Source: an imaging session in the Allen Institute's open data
# A motor cortex neuron that earned water, then burst with empty licks

A mouse was given water whenever one neuron in its motor cortex fired enough. The neuron did the job on 59 of 77 completed trials. But it had a second habit that nobody had asked for. When the mouse went back to lick the empty spout after a reward, the neuron burst just as the licking began. Because the next trial could not start until the cell fell quiet, its activity held up the task, once for 33 seconds. The cell that earned each reward could also delay the next one.

Halfway through the session, which lasted only 14 minutes, the mouse became slow to collect its water. The neuron sank back to its resting level, and several neighbours changed their response to reward, two of them from excitation to suppression. This small patch of cortex reflected licking, drinking and probably the state of the animal, as well as the rule it was meant to learn.

All measurements below come from one session in one mouse. Results from other work and guesses about mechanism are marked as such.

## The circuit and the task

The upper layers of motor cortex combine input from sensory cortex, frontal cortex and thalamus, and pass the result to deeper neurons that project towards the brainstem and spinal cord. Excitatory pyramidal cells there are interleaved with inhibitory interneurons. A brain-computer interface gives one of these cells a known effect on the world. Other work with this task found that mice raise the activity of the chosen cell within tens of trials, while most surrounding cells change little (Daie and colleagues, 2026, preprint).

Here 26 hand-picked cells were imaged about 100 micrometres deep in primary motor cortex, near the top of layer 2/3, in a head-fixed six-month-old female. The field of view was new that day. The mouse carried a calcium indicator transgene directed at VGLUT2-expressing neurons, but had also received a virus that expresses another indicator, jGCaMP8s, in neurons generally. The cells therefore cannot be assumed to be excitatory. Their fluorescence is a slow, indirect measure of firing.

After nearly four minutes of rest, the task began. A tone opened each trial. Whenever the chosen cell, called the conditioned neuron, was brighter than a threshold, a spout stepped towards the mouth, faster for stronger activity. If it travelled 6 millimetres within 10 seconds, a lick released water. The cell then had to drop below threshold briefly before the spout withdrew and another trial could begin.

The cell really did drive the spout. Steps followed its fluorescence by about 0.4 seconds, a delay imposed by the apparatus, and its trace reproduced the outcome of 74 of the 77 trials. Its activity is given below as a percentage above its quiet baseline, and responses of its neighbours as a percentage of their own mean brightness.

## The conditioned neuron bursts as dry licking begins

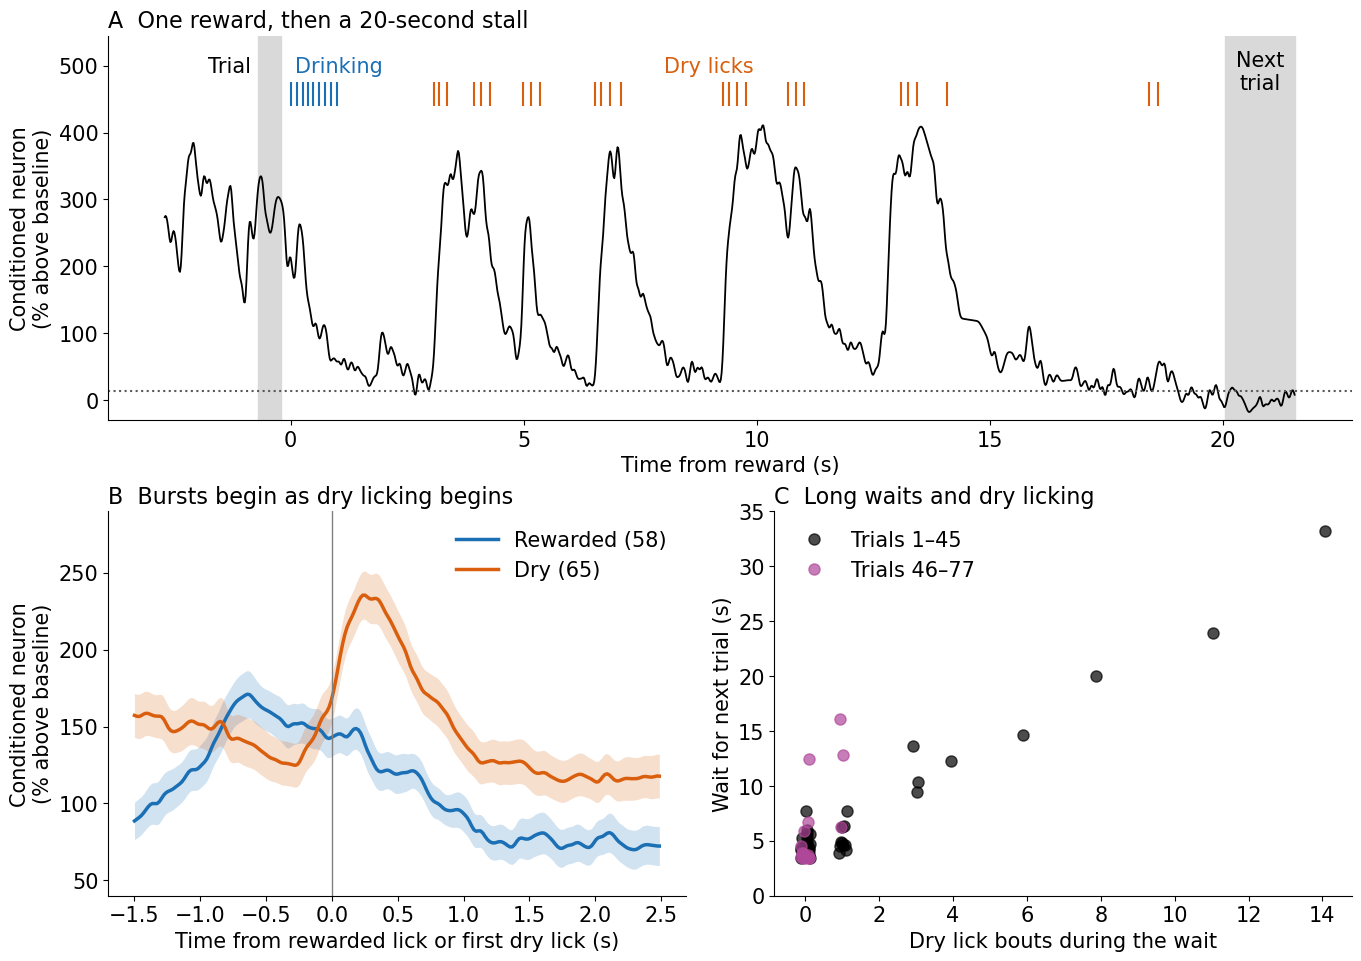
*A: one trial and the wait that followed; the dotted line is the threshold. B: average activity around the lick that released water or the first lick of a dry bout, with standard errors. C: each point is the wait after one reward.*

While waiting for the next trial, the mouse made 65 bouts of licking that released no water. A typical dry bout had three licks. Around the start of these bouts, the conditioned neuron rose by an average of 90 percentage points. A third of the rise was complete when the tongue first touched the spout, half by 0.05 seconds later, and the peak came at about 0.25 seconds. It rose in 77% of the bouts. At randomly chosen moments in the waits with the same starting brightness, it changed by −2 points, with a chance range of −23 to +21.

Drinking brought no such rise. Over the same interval around the rewarded lick, the cell fell by 27 points. It had usually just burst to move the spout, but the difference held for bouts that began from similar brightness and for bouts of similar length. Even a single dry lick came with a rise, averaging 61 points. The rise did not measurably shrink as a wait dragged on. Nor was it a general brightening of the tissue, since the median neighbour changed by only 2% to 3%.

Neither the burst nor the lick reliably came first. During long waits, 45% of the cell's sharp rises fell within 0.3 seconds of the start of a bout, against 21% expected by chance. They fell on both sides of the first touch, 19% just before it and 26% just after.

Neurons in monkey motor and premotor cortex are known to fire more when a trial goes unrewarded (Ramkumar and colleagues, 2016). But these bursts begin too early to be easily explained as a response to missing water. A better guess is that the cell takes part in the act of trying for the spout, whether through the tongue, the jaw or an accompanying forelimb movement. The same act could be how the mouse drives the spout during trials, when licks that fall short go unrecorded. No body movements were available to test this.

## The bursts stall the task

The usual wait from reward to the next tone was 4.6 seconds, and the shortest was 3.4. Eleven of the 59 waits lasted between 9 and 33 seconds. These stalls took up 21% of the session, yet held 55% of the time the cell spent in large bursts, meaning more than 200% above baseline. They also held 54 of the 65 dry bouts. Longer waits leave more time to lick, but in the first 45 trials bouts also came about twice as often per second in stalls as in other waits.

Over the whole session, 82% of large-burst time fell outside the trials, in the 53% of the session when activity could earn nothing. The rules create part of this imbalance, because high activity ends a trial and prolongs a wait. The threshold was also low: the resting cell was above it two-thirds of the time.

The pattern nonetheless suggests a loop that runs through the animal and the apparatus. The cell is still active after drinking, so the spout stays within reach. The mouse tries it again, the cell bursts as it does so, and the spout stays longer. Daie and colleagues reported that lingering activity lengthens waits as mice learn. This session suggests one way such activity can be renewed.

The loop is not the whole explanation. Each of the first eight stalls contained 3 to 14 dry bouts, but the last three contained one or none. At rest the cell could also remain above threshold for up to 15 seconds. Repeated tries at the spout may extend episodes that the circuit can sustain by other means.

## The cell outperformed its resting activity as the task grew harder

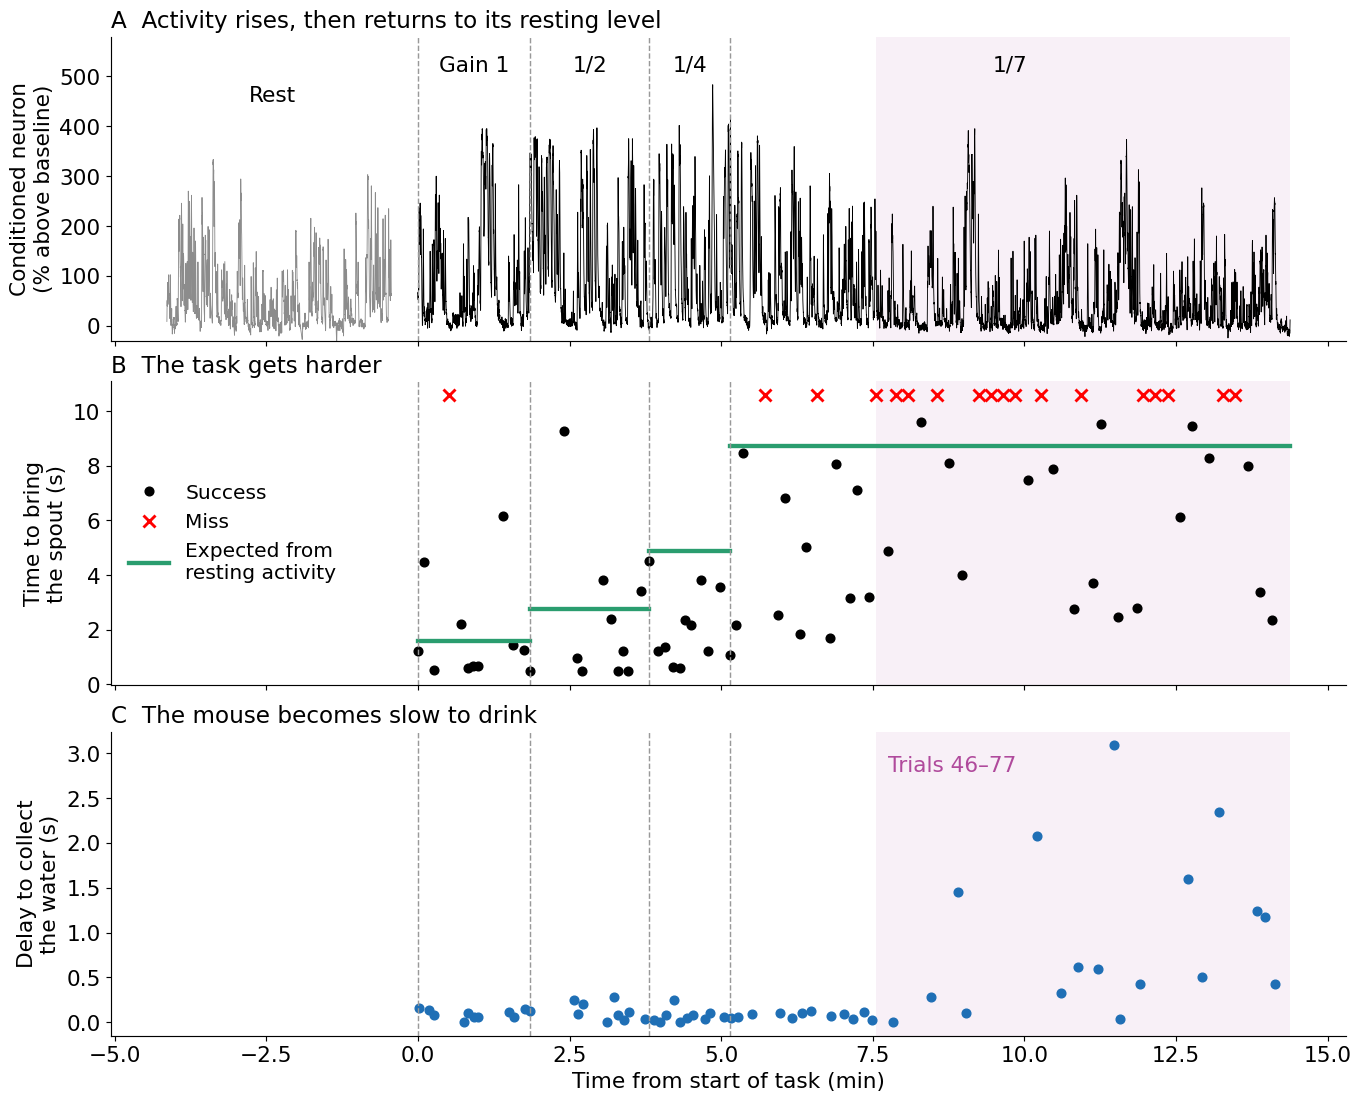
*Dashed lines mark the start of the task and three cuts in gain, the spout speed produced by a given amount of activity. Green lines show the median time that resting activity would have needed. Shading marks the late period.*

The task began very easy. The cell's resting activity, played through the same rule, would have succeeded on 98% of trials, so the early successes say nothing about learning. The experimenter then cut the gain roughly every ten trials, to a half, a quarter and finally a seventh of its first value. The last setting was in place by trial 32.

For a while the cell largely kept up. At a quarter of the original gain it brought the spout in a median of 1.8 seconds, where resting activity would have needed 4.9 seconds and activity from the first eleven trials 4.3 seconds. At a seventh, in trials 32 to 45, it took 4.1 seconds against 8.7 for rest. It succeeded on 12 of those 14 trials, where rest predicted 57%.

Its mean activity went from 56% above baseline at rest to 86% in the first eleven trials and 125% in the next ten. The increase was fairly selective. Between rest and the first 45 trials, its total brightness rose by 29%, more than that of any other cell. The median neighbour changed by −1%, although two rose by 21% and 23%. Only one of the 25 neighbours reliably joined it in the last second of the spout's approach.

This fits the rapid, sparse learning described in other mice, but falls short of proving it. Much of the extra activity came during stalls: outside them the cell brightened by 14%, less than those two neighbours. In a fixed three-second window after the tone, activity averaged 65% in trials 2 to 11 and 119% in trials 22 to 31, but it varied so much between trials that the increase over the early trials was not statistically secure. The mouse may simply have made more use of an action that already recruited this cell. Nothing here requires a change in synapses.

## The neighbours have two styles of activity

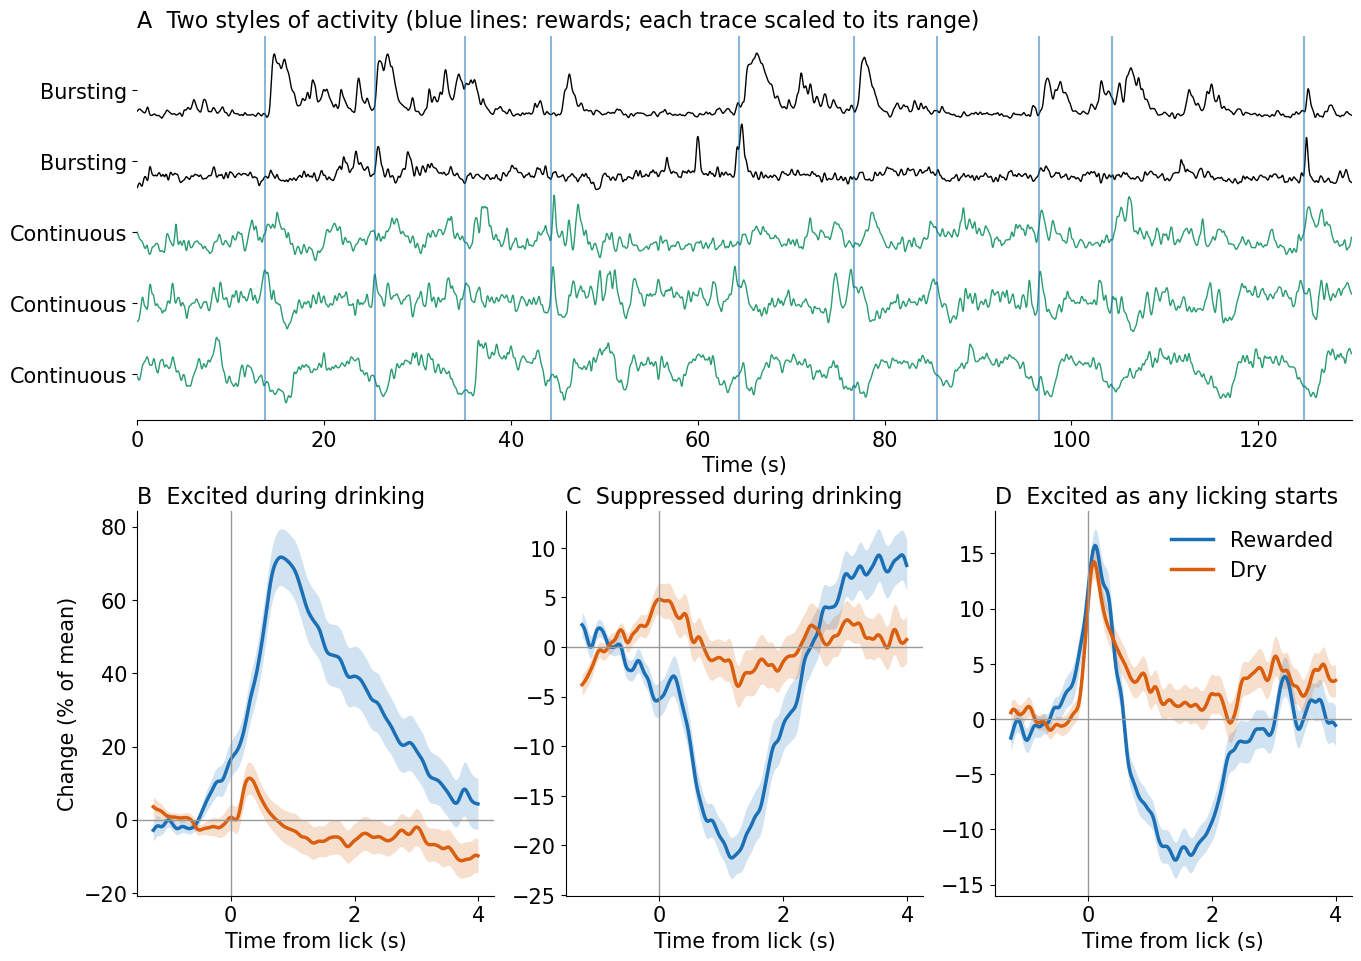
*A: five neighbours recorded together. B to D: three of them, averaged around the lick that released water or the first lick of a dry bout.*

Fifteen cells, including the conditioned neuron, sat at a quiet baseline and produced distinct bursts. The other eleven fluctuated continuously, with dips as well as peaks, as expected of cells that fire most of the time. The boundary was narrow, but the same two groups separated at rest and during the task.

The continuous cells were more consistently tied to the task. All 11 changed their activity in the three seconds after reward, by more than they did at randomly shifted times. Only 6 of the 14 bursting neighbours did so. The continuous cells also shared more of their fluctuations. At rest, the average correlation between two of them was 0.18, against 0.09 between two bursting cells. No pair behaved like the same cell recorded twice.

A reasonable guess is that many continuous cells are inhibitory interneurons and the bursting cells are pyramidal. Interneurons commonly fire at higher rates and pool input from many nearby cells, and the virus could have labelled them. Other work shows that interneurons containing the peptide VIP are recruited by reward and punishment across the cortex (Szadai and colleagues, 2022). But no marker identifies any cell here, and light from surrounding axons and dendrites can also make a trace look continuous. Because the cells were hand-picked, eleven in 26 is not an estimate of their abundance.

## The neighbours tell drinking from licking

Collecting the reward engaged far more of the circuit than did the approach of the spout. Seventeen of the 25 neighbours responded, in a sequence lasting two to three seconds. Four peaked about 0.1 seconds after water was released. They were already rising before it came and also rose with dry licks, so they probably follow the licking. Three more peaked at about 0.4 seconds, and one at 0.8 seconds. Two continuous cells dipped most deeply at about 1.2 and 1.4 seconds, as a typical 1.2-second drinking bout ended.

Dry bouts allow licking to be partly separated from water. One continuous cell responded almost equally at the start of both kinds of bout, rising by 13% with water and 11% without. One bursting cell rose by 63% with water and barely changed over the same interval without it. When only bouts of similar length were compared, it still rose by 66% against 6%. Another continuous cell fell by 19% with water and 2% without, although long dry bouts lowered it by 8%, so some of its suppression reflects licking itself.

Together, the neighbours identified a bout as rewarded or dry 83% of the time on held-out trials, where chance was 50% and their activity before the lick gave 64%. On the seven trials in which the mouse left the spout waiting for over a second, the large rise and the large dip both came with the delayed drink. Arrival of the spout was not enough to produce them. On those trials the rise was already under way before the tongue touched the spout, so water cannot be its only trigger.

The circuit thus distinguishes drinking from a brief try at an empty spout. Such signals could be useful for learning, but their source may be ordinary: taste, swallowing, the click of the valve, or a different posture while drinking, which could also shift the brain slightly. Rewarded bouts also always followed a moving spout, and dry bouts did not.

## Halfway through, the mouse and the cell let go

Through trial 45, the mouse collected water a median of 0.09 seconds after the spout arrived, and never took longer than 0.3 seconds. From about seven and a half minutes onward, the median was 0.59 seconds, and 7 of 17 rewards waited more than a second. Dry licking almost vanished, with 3 bouts against 62 before. This dividing line was chosen after seeing the behaviour, and the change was not instantaneous.

The conditioned neuron's mean activity fell from 102% above baseline to 50%, close to its resting 56%. The decline had begun before the mouse slowed, with activity averaging 88% in trials 32 to 45. With no further change in gain, success fell from 12 of 14 trials to 17 of 32. That is 53%, about what resting activity would have achieved. The water kept coming, but the cell no longer did better than it had with no task at all.

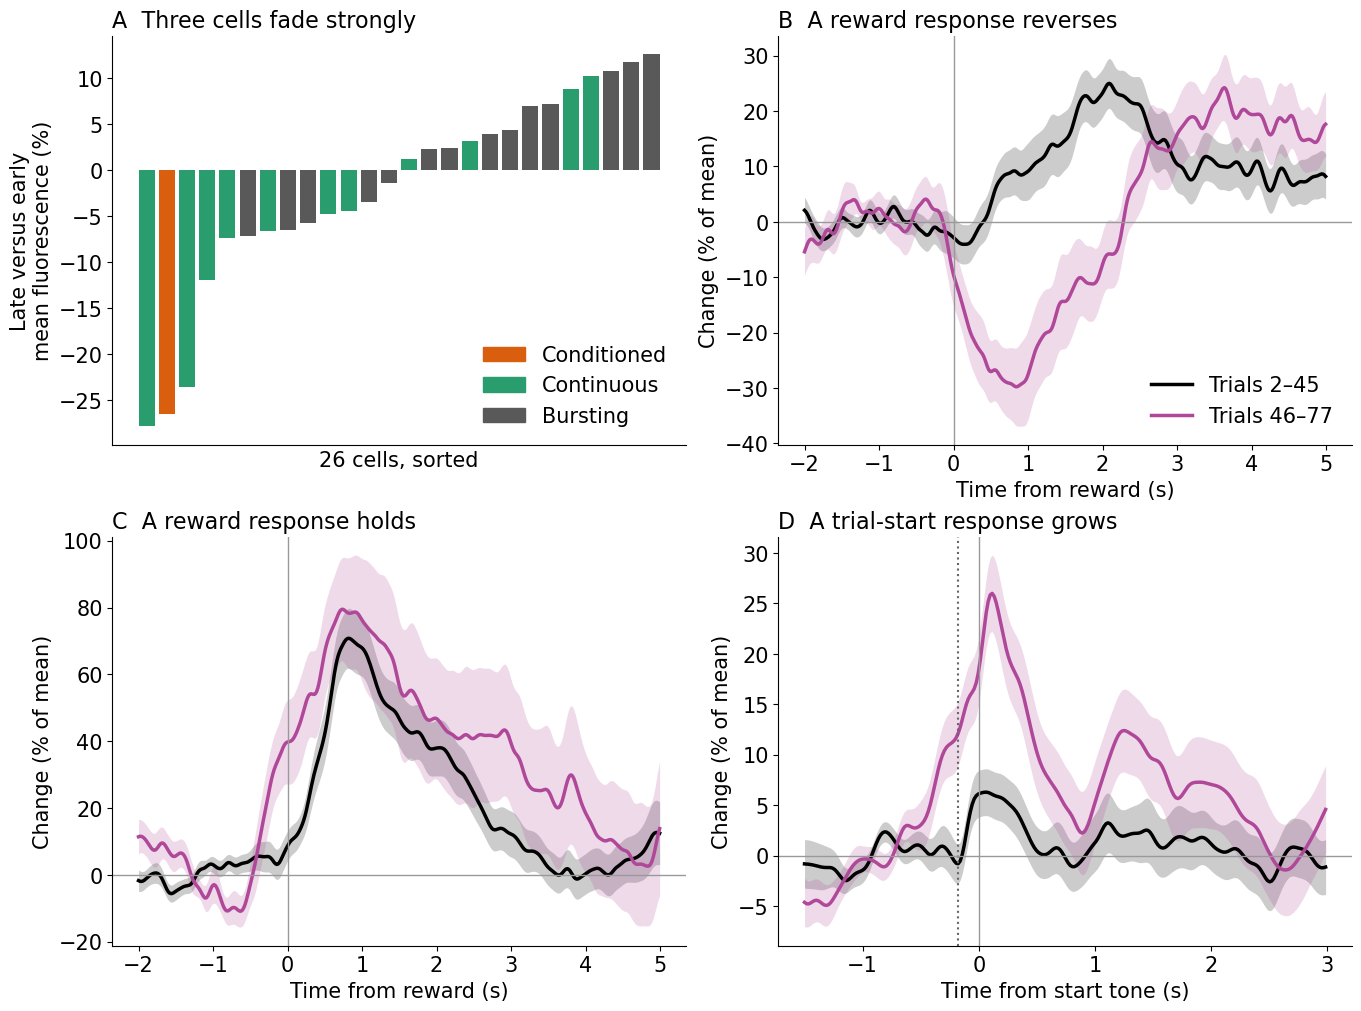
*A: change in mean brightness between the early and late periods. B and C: reward responses of two neighbours. D: the average of two other neighbours around the tone; the dotted line marks withdrawal of the spout. Black is early and purple is late.*

The field did not simply fade. The conditioned neuron and two continuous cells lost 24% to 28% of their total brightness, while the median neighbour gained 1%. The brain did drift, by a few micrometres sideways and by less than two in depth, and the conditioned neuron's baseline dimmed by about 8%. But its activity had already halved before most of that drift, and late bursts still reached about 400% above baseline. The cell remained able to fire strongly and did so less often.

The likeliest explanation is a loss of motivation, which removed some of the input driving the cell. Satiety after 42 rewards is one candidate, and discouragement after a sevenfold cut in gain is another. They cannot be separated here. Pupil recordings were not available, so arousal is inferred only from licking.

## Reward responses shift late in the session

For the first half of the session, the neighbours' pattern of response to reward was stable. The pattern in trials 2 to 16 correlated at 0.71 and 0.68 with those of the next two groups of 14 rewards, about what random groups gave. Its correlation with the last 14 rewards was only 0.35, lower than in virtually all of 1,000 random groupings.

Eight of the 25 neighbours changed their reward response over the session. Two continuous cells clearly reversed sign, one from +14% to −18% and the other from +13% to −11%. In the first, excitation still came, but only after a deep new dip. One bursting cell almost lost its response, falling from 21% to 2%. Yet the two clearest drinking cells kept theirs: the excited one went from 55% to 63%, and the suppressed one from −20% to −23%.

Meanwhile the response of two continuous cells around the start of the trial grew, from 3% and 5% to 17% and 21%. Part of this growth came from misses, which had become common and were followed by the largest responses. Late in the session the rise began about half a second before the tone, even before the spout withdrew. It may partly reflect anticipation of the next trial.

These changes need not be plasticity. Late rewards came further apart, were taken with fewer licks and coincided with drift. Once such differences were allowed for, at most two of the eight cells kept a clear trend with time. Correlations hint at a change of state as well. Among continuous cells, the average fell from 0.18 at rest to 0.09 while the mouse worked eagerly, then returned to 0.16.

The working picture is that a few cells follow the act of drinking faithfully, while others combine it with input that depends on how engaged the animal is. The conditioned neuron probably drew on such input too. It beat its resting activity while the mouse was keen enough to lick an empty spout, and stopped doing so when the mouse began leaving water to wait.

